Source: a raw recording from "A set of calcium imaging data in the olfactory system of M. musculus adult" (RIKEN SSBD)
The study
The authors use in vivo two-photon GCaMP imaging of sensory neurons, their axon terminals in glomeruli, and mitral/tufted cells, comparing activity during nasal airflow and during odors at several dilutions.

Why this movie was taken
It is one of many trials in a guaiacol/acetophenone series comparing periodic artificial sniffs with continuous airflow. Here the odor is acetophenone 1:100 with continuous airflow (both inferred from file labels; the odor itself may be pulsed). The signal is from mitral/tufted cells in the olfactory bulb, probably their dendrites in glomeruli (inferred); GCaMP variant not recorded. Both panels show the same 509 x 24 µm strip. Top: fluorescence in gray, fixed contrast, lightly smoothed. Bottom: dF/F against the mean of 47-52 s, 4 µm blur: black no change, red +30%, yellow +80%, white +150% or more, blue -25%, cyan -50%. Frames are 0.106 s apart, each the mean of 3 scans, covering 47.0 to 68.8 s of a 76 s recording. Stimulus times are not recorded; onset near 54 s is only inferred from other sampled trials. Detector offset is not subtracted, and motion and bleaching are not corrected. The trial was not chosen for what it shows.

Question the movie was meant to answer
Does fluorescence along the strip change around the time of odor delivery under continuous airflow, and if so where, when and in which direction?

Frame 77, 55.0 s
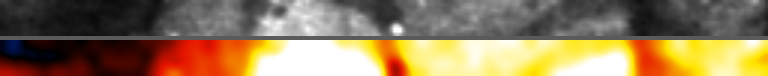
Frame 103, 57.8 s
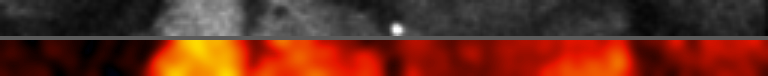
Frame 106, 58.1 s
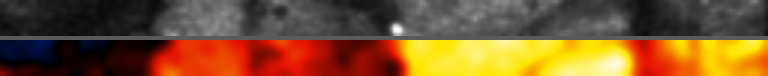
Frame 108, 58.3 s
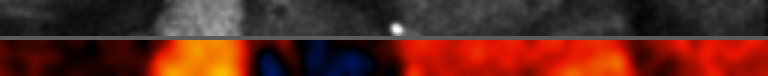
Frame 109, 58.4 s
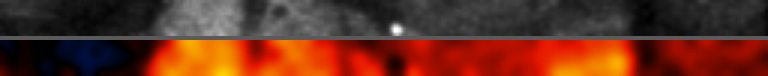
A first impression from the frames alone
One glomerulus fires in the late phase, nearly opposite to its touching neighbour. Seen: the narrower patch peaks about 0.24 s after the second patch in a 0.6 s cycle. It is high when the others are low (57.8, 59.6, 60.8 s) and low when they are high (58.1, 58.7, 59.8 s). At rest the two neighbours are essentially uncorrelated, and after the odor the narrower patch falls without any other glomerulus rising, so opposition is not fixed. Inference: acetophenone may give this glomerulus a late phase through delayed receptor input, feed-forward inhibition followed by release, or lateral inhibition recruited only by strong activity. Phase could then carry odor identity without inhaled airflow as a clock.

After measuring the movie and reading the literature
One smell makes one glomerulus fire late
During rapid puffs of acetophenone, one olfactory relay station in the mouse brain lights up about a quarter to a third of a second after its touching neighbour in all three trials of this smell opened, but not with guaiacol or plain sniffing, and it stays bright longer when no further puff follows.

What could not be tested comes first: no sensory-terminal movie, other pulse spacing, true single pulse or blocked interneurons was available, so the cause is open. All evidence is one field, probably one animal, with three acetophenone trials.

Acetophenone seems to come in ten pulses, since a 0.6 s rhythm appears only with odor under continuous airflow. The narrow patch, G1, peaks about 0.22 s after G3 and 0.35 s after its touching neighbour G2, the earliest. The first reader's opposition is real (correlation with G2 -0.71), although 0.24 s is the lag behind G3 or the lead over the next G2 peak.

The late phase repeats in 3 of 3 acetophenone trials. It is absent in 3 of 3 guaiacol trials and in 2 of 2 clean-sniff baselines, where G1 and G2 move together (+0.89 in 124). The phase flips sharply at the border and survives background subtraction, so scatter, motion, averaging or excerpting are poor explanations. The non-excited patch G0 is weakly late too, so uniqueness holds only among excited glomeruli.

The last pulse offers a natural, imperfect test. After 27 of 27 earlier pulses G1 falls by 0.18-0.95 dF/F between 0.25 and 0.5 s; after 3 final pulses it changes by +0.02, -0.11 and -0.10. In raw frames at the time of the missing next pulse, G1 stands above trend in 3 of 3 (+0.46, +0.52, +0.73), while G2-G5 show no clear excess in 12 of 12 ROI-trials. Purely excitatory summation cannot give more signal with fewer pulses. So either each next pulse suppresses G1, or odor end itself excites it.

Several results weaken the bulbar-inhibition reading. Guaiacol drives other glomeruli hard without pushing G1 below baseline. G2's slow guaiacol response is hardly cut by pulses. G1 shows no clear dip before its first rise. In 121 the absolute value after the last pulse ranks only 4th of 10, and in 124 clean sniffs continue. G0 shares the effect (+0.17 to +0.41), which could be shared inhibition or scattered light. Published glutamate imaging finds tuft calcium closely mirrors its input, so receptor block at peak odor remains open.

Phase could carry odor identity without sniffing as the clock, but here the odor pulses are the clock. Odor-specific glomerular timing is known and, judging by title and label, is the topic of the likely source paper, which I could not open. I rate this a clear new case of a known kind. The shortened burst is the part worth following.

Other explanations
1. Late sensory input already modulated in the receptor axons (slow sorption, spike block at peak odor, peripheral antagonism): about 0.3. For: odor-specific OSN latencies and glutamate input that mirrors tuft calcium. Against only its simplest form: a fixed delay or any purely excitatory summing input misses the long last burst. Block relieved as odor clears would fit everything and needs terminal imaging.
2. OFF or rebound response, or a different valve sequence at odor end: about 0.12. Fits the last burst (3 final pulses only) and cannot be separated from pulse omission here; does not explain lateness from pulse 1.
3. Imaging artefact: under 0.03. The opposition sits in single frames with a sharp border, is odor-specific and repeats 3 of 3; averaging three scans (0.106 s) blurs timing but cannot create a 0.35 s offset within a frame; the fixed detector offset and baseline alter size, not phase; the excerpt covers the whole odor period.
4. Fixed opposition of G1 and G2: excluded here. They correlate at +0.89 during clean sniffs in 124.

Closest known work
Nearest: PMC8059884 (passages opened): glutamate onto M/T tufts has onset latency and duration that vary by glomerulus and odor, the same glomerulus differing between odors (onset 10th-90th percentile 192-451 ms). Same: odor-specific late timing. Left as new relative to the passages read: the opposition of touching tufts in a pulse train, and the G1 excess when no next pulse comes.
PMC6597857 (passages opened): artificial inhalation, GCaMP in M/T cells; late-phase responses in some, rapid feed-forward inhibition suggested. No neighbour opposition in the passages read.
PMC8578712 (passages opened): blocking GABA-B or multisynaptic excitation hardly changes inhalation-linked timing of glutamate input onto most tufts imaged, favouring a sensory origin; one group of glomeruli slowed by about 0.26 s under the glutamate blockers.
PMC12236928 (passages opened): M/T cells of late glomeruli are mostly inhibited early in odor delivery although their glomeruli are excited. Similar filter, at cell level, awake mice.
PMC9145232 (passages opened): M/T cells follow 2-20 Hz odor pulses at constant airflow; inhibition shapes the coupling.
PMC8127944 (opened): plume-following M/T glomeruli; term search found nothing on negative coupling.
PMC3610170 (opened): M/T glomerular dynamics; passages returned were methods only, second term search had no match.
PMC6768483 (opened) and PMC10957668 (opened): used for citations and background; no matching result in the passages read.
Iwata 2017: not accessible.

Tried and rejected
Crosstalk or scatter as cause of G1's phase (sharp border; gap subtraction moves the lag by 10 ms or less). Chance (37 overlapping null windows per trial; in 124 the null maximum is 0.24 against 0.436 because clean sniffs also drive G1). Fixed opposition of neighbours. G2 as sole inhibitor: its swing fades from about 2.1 to 0.38 while G1's stays at about 0.5-0.8 in the main movie. Purely excitatory pulse summation. A signed linear kernel was also fitted: 0.75-0.79 of variance in the two continuous trials against 0.96-0.98 for G3. Per-cycle peak picking of G1 in guaiacol was too noisy to use. Searches on neighbour opposition and late glomeruli found no direct match.

